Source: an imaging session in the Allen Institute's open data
# A motor cortex neuron seems to get better at a task that never pays

For about four minutes, one neuron in the motor cortex of a mouse controlled a water spout. It brought the spout into the reward zone on all 31 completed trials. No lick was ever registered, and so no water was ever delivered.

The neuron nevertheless did something that could pass for learning. Halfway through, its calcium transients grew into large bursts, and the spout's median trip shortened from 1.9 to 0.8 seconds. Three neighbouring cells showed no such gain. Yet the very first trip had already been fast, and the cell gained at least as much just after the spout had arrived, when it could no longer help. By the last few trials the gain had faded.

The likeliest reading is that this cell responds to the spout, or to what the mouse does about the spout, and that the strength of this response changed. Because the cell also drove the spout, a stronger response looked like greater skill. The evidence comes from four cells in one mouse, so it shows what can happen and says nothing about how often.

## The circuit and the task

The upper layers of motor cortex link sensation to action. In the whisker part of motor cortex, single pyramidal neurons receive input from both somatosensory cortex and thalamus (Goz and Hooks, 2023, eNeuro), and the strongest local pathway runs from layer 2/3 down to the output cells of layer 5 (Hooks and colleagues, 2011, PLoS Biology). A brain-computer interface gives one upper-layer cell, the conditioned neuron, a direct effect on the world. Rewarded mice raise that cell's activity within tens of trials, while most surrounding cells change little (Daie and colleagues, 2026, bioRxiv preprint).

This mouse was a five-month-old female, head-fixed in a tube. She carried the red calcium indicator jRGECO1a under the Thy1 promoter, which labels cortical pyramidal neurons (Dana and colleagues, 2018, PLoS One). Four hand-picked sites the size of cell bodies were followed in primary motor cortex, about 19 times a second. The nominal depth was 125 µm, although a scan taken shortly beforehand is labelled 250 µm. Either way, they are presumably pyramidal cells of layer 2/3. The mouse had also been prepared for work on the noradrenaline neurons of the locus coeruleus, but no signal here can be assigned to those neurons. Her training history is not recorded.

Each trial began when the spout withdrew by 8 mm. A tone followed 0.19 s later. The brighter the conditioned neuron then became, the faster the spout stepped back, and eleven steps brought it into the zone where a lick would release water. The cell's fluorescence led the steps by 0.1 to 0.2 s. With no lick, the spout waited there and withdrew again 6.3 s after arriving.

A main run of 27 trials was followed by a pause of about 50 s and four more trials. The first trial of each run began just before imaging did, which leaves 29 for averaging responses. "First half" and "second half" refer to the two remaining sets of 13 trials in the main run. Activity is given as the percentage by which fluorescence exceeds the cell's own slowly drifting baseline.

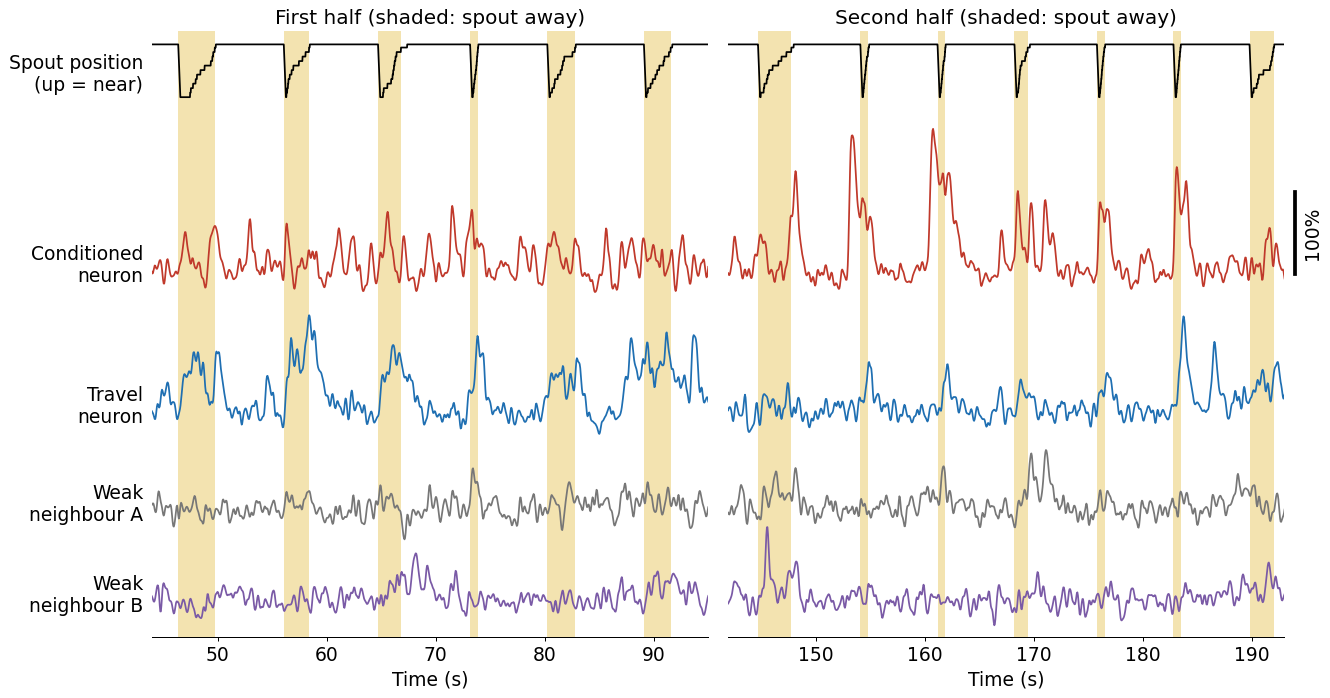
The excerpts show the four cells, with the spout's position reconstructed from its step commands. Two cells have large, clear transients: the conditioned neuron, and a cell called here the travel neuron. The other two, weak neighbours A and B, rarely rise far above the noise.

## The departing spout excites the cell that brings it back

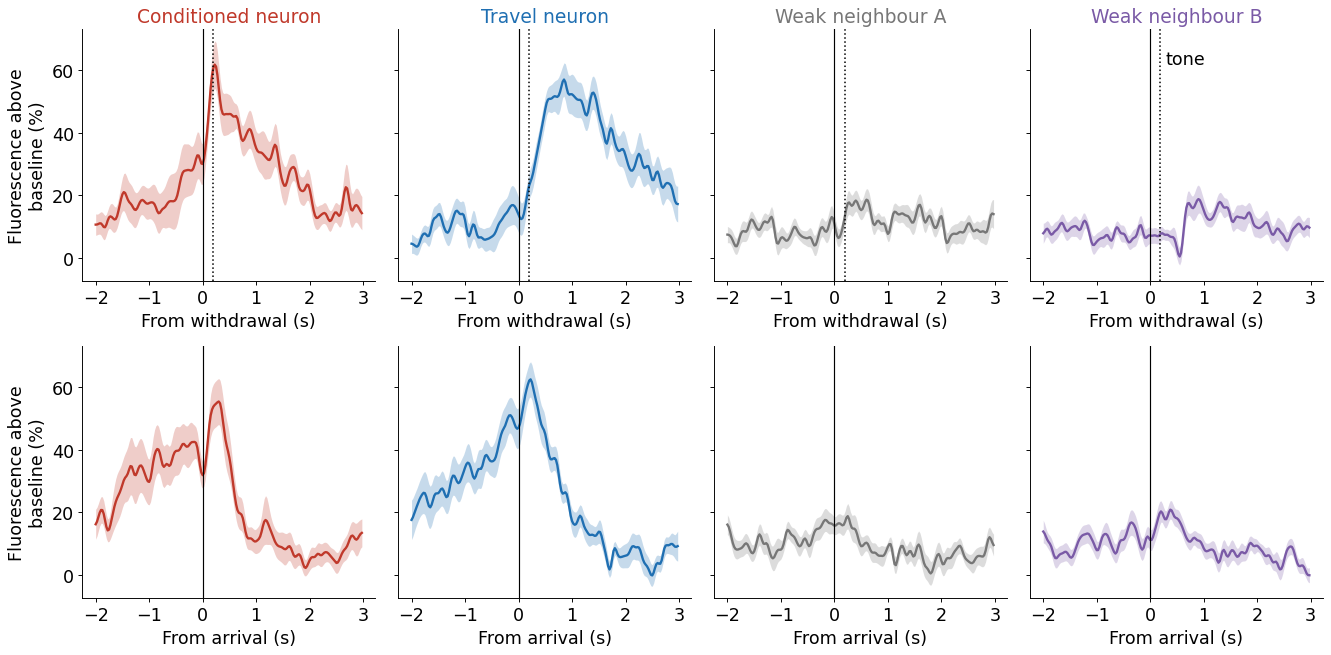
The conditioned neuron responded almost as soon as the spout left, as the upper row of averages shows (shading is the standard error). Its fluorescence averaged 22% in the second before withdrawal, was halfway to its peak after about 0.1 s, and peaked at 62% after 0.23 s. Before the tone sounded it had gained 20 percentage points on that preceding second, or 13 on its level just before withdrawal (p = 0.03). The margin is only a frame or two, but it suggests that the trigger was the withdrawal itself, perhaps the motor's noise or something brushing the whiskers.

The travel neuron followed about a quarter of a second later, reaching half its peak at 0.35 s and peaking at 57% near 0.85 s. It was the more dependable of the two, rising on 28 of 29 trials compared with 22 for the conditioned neuron. Neighbour A gained only 6 points (p = 0.015), and neighbour B gained no reliable amount over the first second.

The early response explains the speed of the trips. Passing the conditioned neuron's trace through the rig's rule reproduces the real trip times well (correlation 0.84), with a median of 1.3 s from tone to arrival against the real 1.2 s. The same activity, shifted to arbitrary times, would have needed 2.8 s. Being locked to the trial therefore roughly halved the trip.

Success itself demanded nothing. The threshold for moving the spout was so low that the cell's signal exceeded it in 57% of frames, and even between trips it issued 3.5 step commands per second. Every time-shifted trial would have finished within the 10 s allowed.

The probable mechanism is a short loop through the outside world: the spout leaves, sensory input or a quick reaction excites the cell, and the cell pulls the spout back. Daie and colleagues deliberately chose cells with weak trial-start responses, because such responses can support good performance without learning. This cell illustrates the reason.

## A neighbour stays on for the length of the trip

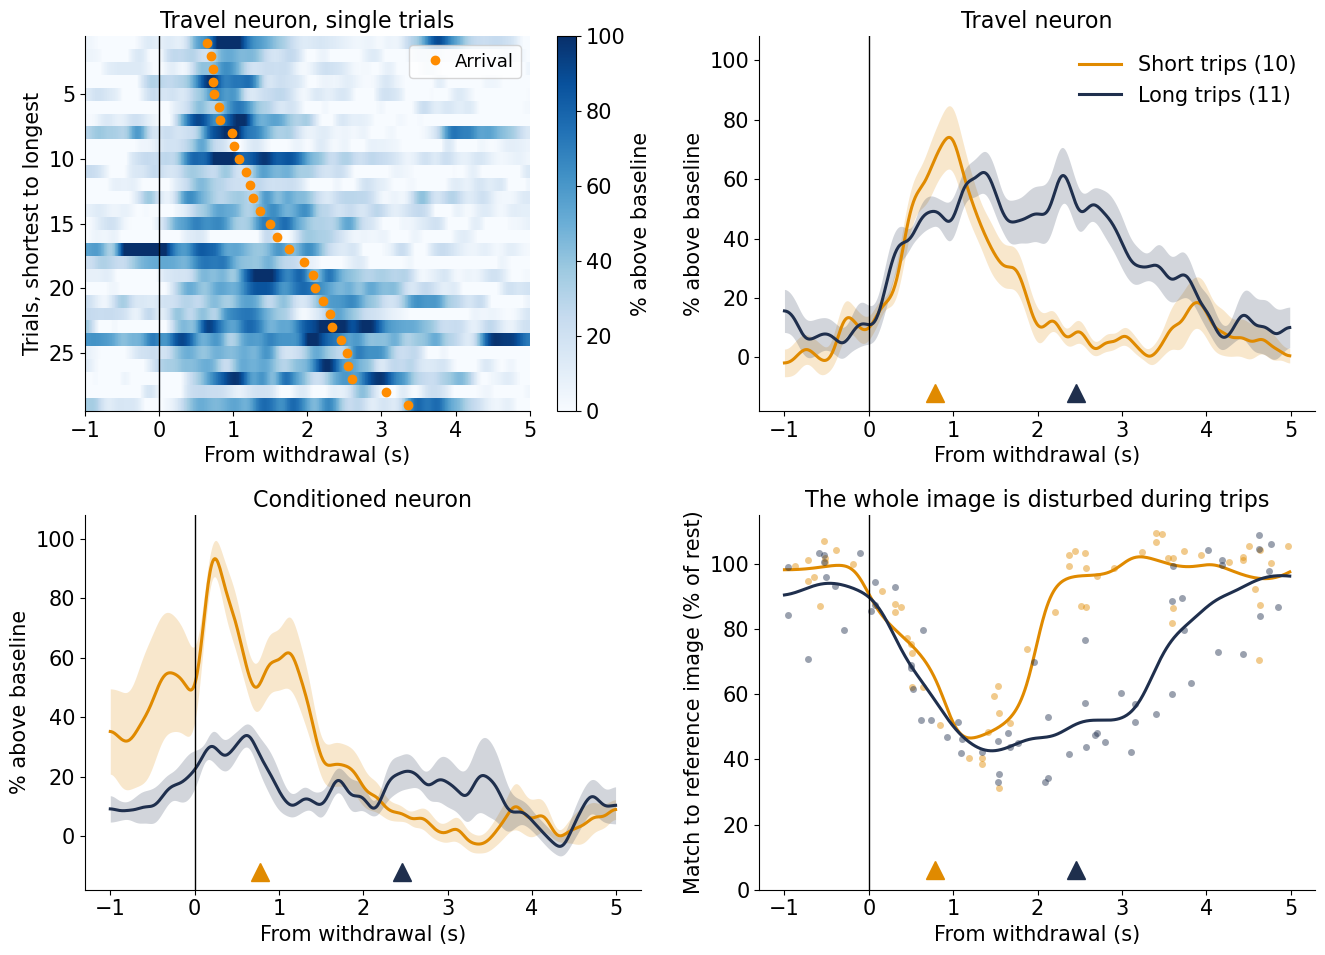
The travel neuron had no control over the spout, yet its activity lasted about as long as the spout kept coming. In the figure, triangles mark the typical arrival on short trips (under 1.1 s from withdrawal) and long trips (over 2 s). The cell began both kinds alike, averaging 49% and 44% over the first second. About two seconds in, it had fallen to 12% on short trips but still stood above 50% on long ones (p = 0.002). The link with trip length survived allowing for time in the session (correlation 0.56). After arrival the cell peaked within about 0.2 s and had fallen halfway to rest by 0.7 s.

The conditioned neuron showed the opposite pattern. It differed at the start, with 64% on short trips and 30% on long ones, as it must if it sets the speed. Two seconds in, it no longer told them apart. One cell's initial burst thus set the length of the trip, and the other cell's activity reflected that length.

After the spout reached its end stop, the conditioned neuron went on issuing commands that moved nothing. Commands that moved the spout predicted 33% of the travel neuron's variance on held-out trials, whereas the ineffective ones predicted 10% or less. For the conditioned neuron itself the two kinds did equally well, at 15% and 16%. The travel neuron is therefore unlikely to be simply copying the conditioned neuron, although anything that accompanies a trip could be driving it.

The match to the trip was imperfect. A description that follows each trip's duration explained 35% of the travel neuron's variance and a fixed response to withdrawal explained 29%, a difference that was not reliable across trials. The cell also passed through a weak spell, visible in the first figure, in which it barely responded during one of the longest trips.

The indicator is unlikely to be stretching out a brief event. Its signal halves in 0.1 to 0.2 s in visual cortex of Thy1 mice (Dana and colleagues), and a slow decay would not last longer on longer trips. The figure's last panel points instead to the mouse's own movement.

## The mouse probably moved on every trip

The microscope's tracking of the brain, sampled about once a second, gives the only indication of what the body was doing. On all 29 trips, the match between the live image and a stored reference fell, typically to about 40% of its resting value. It stayed low for longer on long trips and recovered a second or so after arrival. Brief sideways displacements averaged 0.59 µm within a second of arrival, compared with 0.28 µm at other times (p < 0.01).

The mouse was probably fidgeting or bracing for as long as the spout moved, although widespread neural activity could also alter the image. Whether she was declining to lick, could not reach, or was licking a faulty sensor cannot be determined.

The travel neuron followed this disturbance closely (correlation 0.70), and did so even between trips, when the spout stood still (0.49). Allowing for sideways displacement reduced its trip-related increase only from 38 to 32 points, but allowing for the loss of image match removed most or all of it. The cell may therefore report the mouse's movement more than the spout's. Movement-related signals are widespread in the mouse brain and stronger in motor regions (Wang and colleagues, 2025, Nature Neuroscience). Its signal could also include an optical effect of fast brain motion, as could neighbour B's 9-point rise after arrival.

The conditioned neuron followed the disturbance more loosely (0.38), though enough that its trip response cannot be separated from movement either. Its two largest bursts rose while the image was steady, so motion alone does not produce them.

## The conditioned neuron changes without water

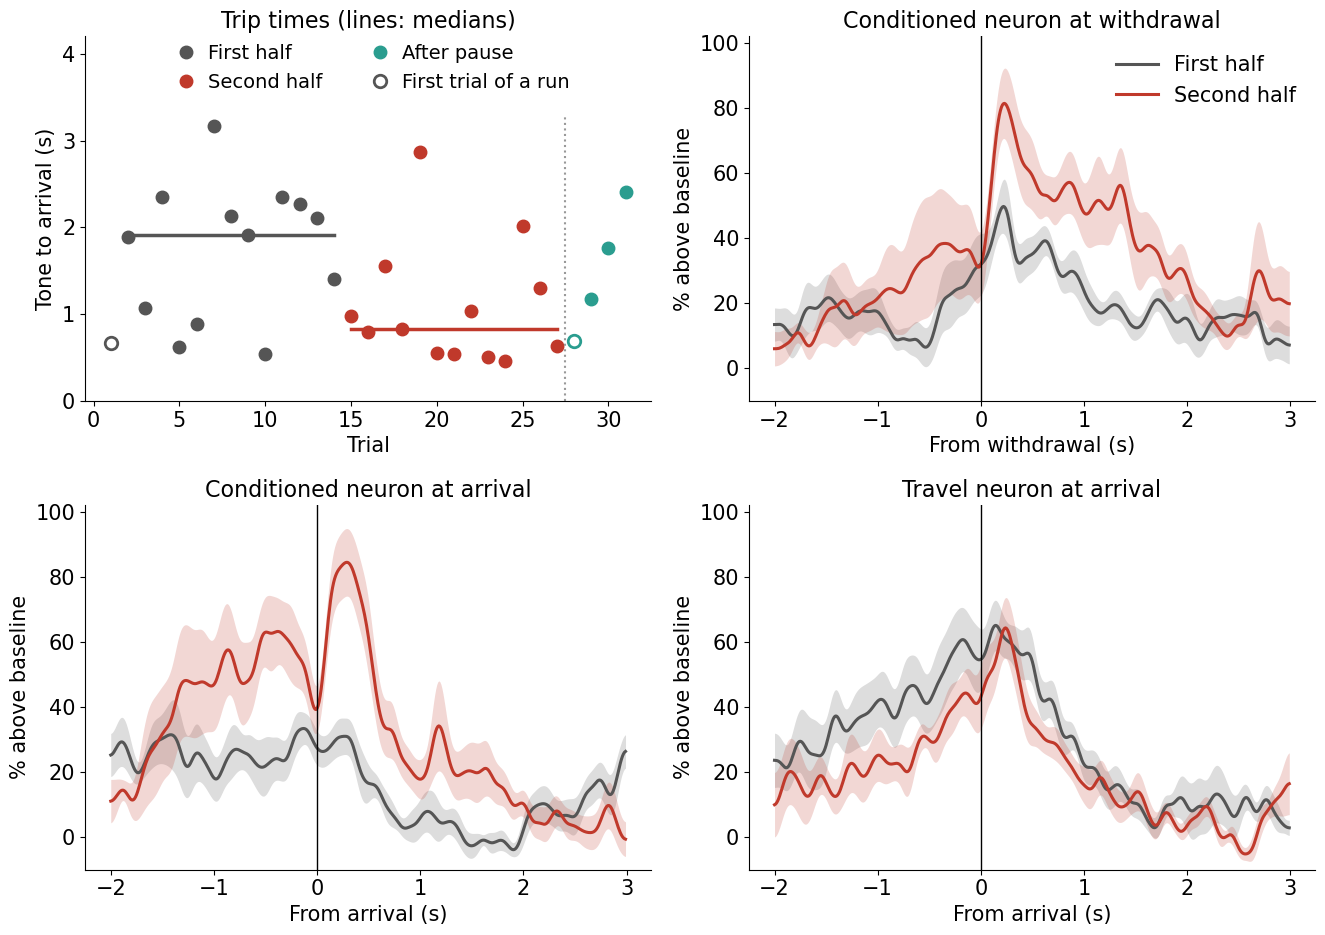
Between the two halves of the main run, the conditioned neuron's activity in the second after withdrawal rose from 35% to 60% (p = 0.007). The median trip from tone to arrival shortened from 1.9 to 0.8 s (p = 0.03). The speeding is the weaker result. The very first trip took only 0.67 s, and across all 27 trials there was no reliable trend (p = 0.11). Three fast late trips also began with the cell already bursting. Without them the gain in activity remained (p = 0.04), but the shortening was uncertain (p = 0.10).

The cell's transients grew larger while coming about as often, roughly one every three seconds. Their median height rose from 52% to 87%, and peaks that at least doubled the baseline went from one to eleven. Average activity rose by 9 points, to about 25%. Most of the extra came around the trips, since the level between them changed little, from 11% to 14%. Timing was what mattered to the spout: trials started at arbitrary moments would have taken almost equally long in either half, 2.8 and 2.7 s.

The neighbours did not share the gain. Over the same second after withdrawal, the travel neuron averaged 44% in the first half and 42% in the second. Neighbour A stayed near 14%, and neighbour B went from 8% to 12%, which was within chance. This argues against a general brightening or a uniform rise in excitability. Three cells are too few to show that the conditioned neuron was singled out because it controlled the spout.

An optical explanation is unlikely. The image was no more disturbed in the second half, the cell's baseline changed by only 2%, and a 3 µm drift in focus had ended well before the change. The brain did settle roughly 0.8 µm to one side at about that time, which could be the trace of a change in posture.

The gain seems not to have lasted. The first trial after the pause was still fast, at 0.69 s, with activity near 70%. But it resembled the session's opening trial, and on both the start of scanning may have startled the mouse. On the next three trials, activity after withdrawal was 30%, 24% and 17%, and the trips took 1.2, 1.8 and 2.4 s. The thresholds had been adjusted slightly, which could affect trip times but would not directly alter the cell's fluorescence. Two of the last three trips before the pause were already slowish, so the pause may not have been the cause.

A gain that comes and goes within minutes suggests a change of state more than a lasting change in synapses. The mouse may have adopted a new posture or a new reaction to the spout. Noradrenergic and cholinergic axons in cortex follow arousal and whisking (Collins and colleagues, 2023, eLife), and could also alter how strongly a cell responds. These are guesses, with no pupil or face measurements to test them. It is also possible that the spout's approach was itself reinforcing, if she had drunk from it on earlier days.

## A second burst comes too late to be useful

In the second half, the conditioned neuron acquired a second burst, peaking about 0.3 s after the spout arrived. Activity at that moment nearly tripled, from 28% to 81% (p = 0.0005). This gain of 53 points was larger, though not reliably so, than the 32 points gained at the peak after withdrawal. The cell brightened from its level at arrival on all 13 trials of the second half, compared with 4 of 13 in the first. The travel neuron's level at the same moment barely changed, at 59% and 55%.

This burst is not a by-product of the cell having caused the arrival. Arrivals simulated at arbitrary times from the same trace were followed by a fall of about 20 points, as the transient that caused them decayed. Real arrivals in the second half were followed by a rise of 37 points. Nor was the burst a fixed echo of withdrawal. It moved with the arrival, and exchanging trip lengths between trials halved it, from 81% to 41%. The difference between halves remained when trip length was taken into account. After the pause, it was back at 30%.

The burst could not shorten a trip that was already over, and no water followed it. It may reflect contact with the spout, or a movement of the face or forelimbs when the spout comes close. In rewarded mice, the conditioned neuron's activity also grows just after reward, which Daie and colleagues attribute to lingering activity from the end of the trip. Here the growth was a separate event with its own rise. That the responses to withdrawal and arrival grew in the same half of the run fits one shared change in how strongly the spout drove this cell.

## The trial binds the two active cells, and little carries over

All six pairs of cells were modestly correlated, from 0.11 to 0.29. For the conditioned neuron and the travel neuron, most of that came from responding to the same events. Their correlation fell from 0.26 to 0.07, within the chance range, once the typical responses to the trial were removed. A large response in one did not predict a large response in the other on the same trial (correlation 0.04). They may draw on largely separate inputs that the task happens to engage together.

The conditioned neuron kept a closer tie to neighbour A, at 0.22 with the trial responses removed. Shared input could explain that, but so could stray fluorescence from the surrounding mesh of axons and dendrites. The distances between the cells are unknown.

Apart from the slow change described above, one trial said little about the next. Successive trip times, and successive responses of either active cell, had correlations within about 0.1 of zero. So few trials could reveal only a strong dependence.

Because withdrawal always came 6.3 s after arrival, the circuit could in principle have anticipated it. There is a hint of this in the conditioned neuron. Five of its twelve largest peaks in the main run fell in the last 1.4 s before withdrawal, and its average climbed by 14 points over the last three seconds. But it climbed on only 16 of 29 trials, and time-shifted traces often produced a change as large (p = 0.17). The travel neuron showed no clear climb. Anticipation is not established.

## What the session adds

Within one small patch of upper motor cortex, one cell marked the beginning of the spout's trip and later also its end, while another was active throughout it, probably along with the mouse's own movement. Neither pattern needed water to be delivered. The cell wired to the spout also showed, for a while, three familiar signs of interface learning: larger bursts, faster trials and no matching gain in its neighbours. Rewarded mice may well learn in the way other work describes. This session shows that, over a few dozen trials, those signs can also appear when nothing is paid.

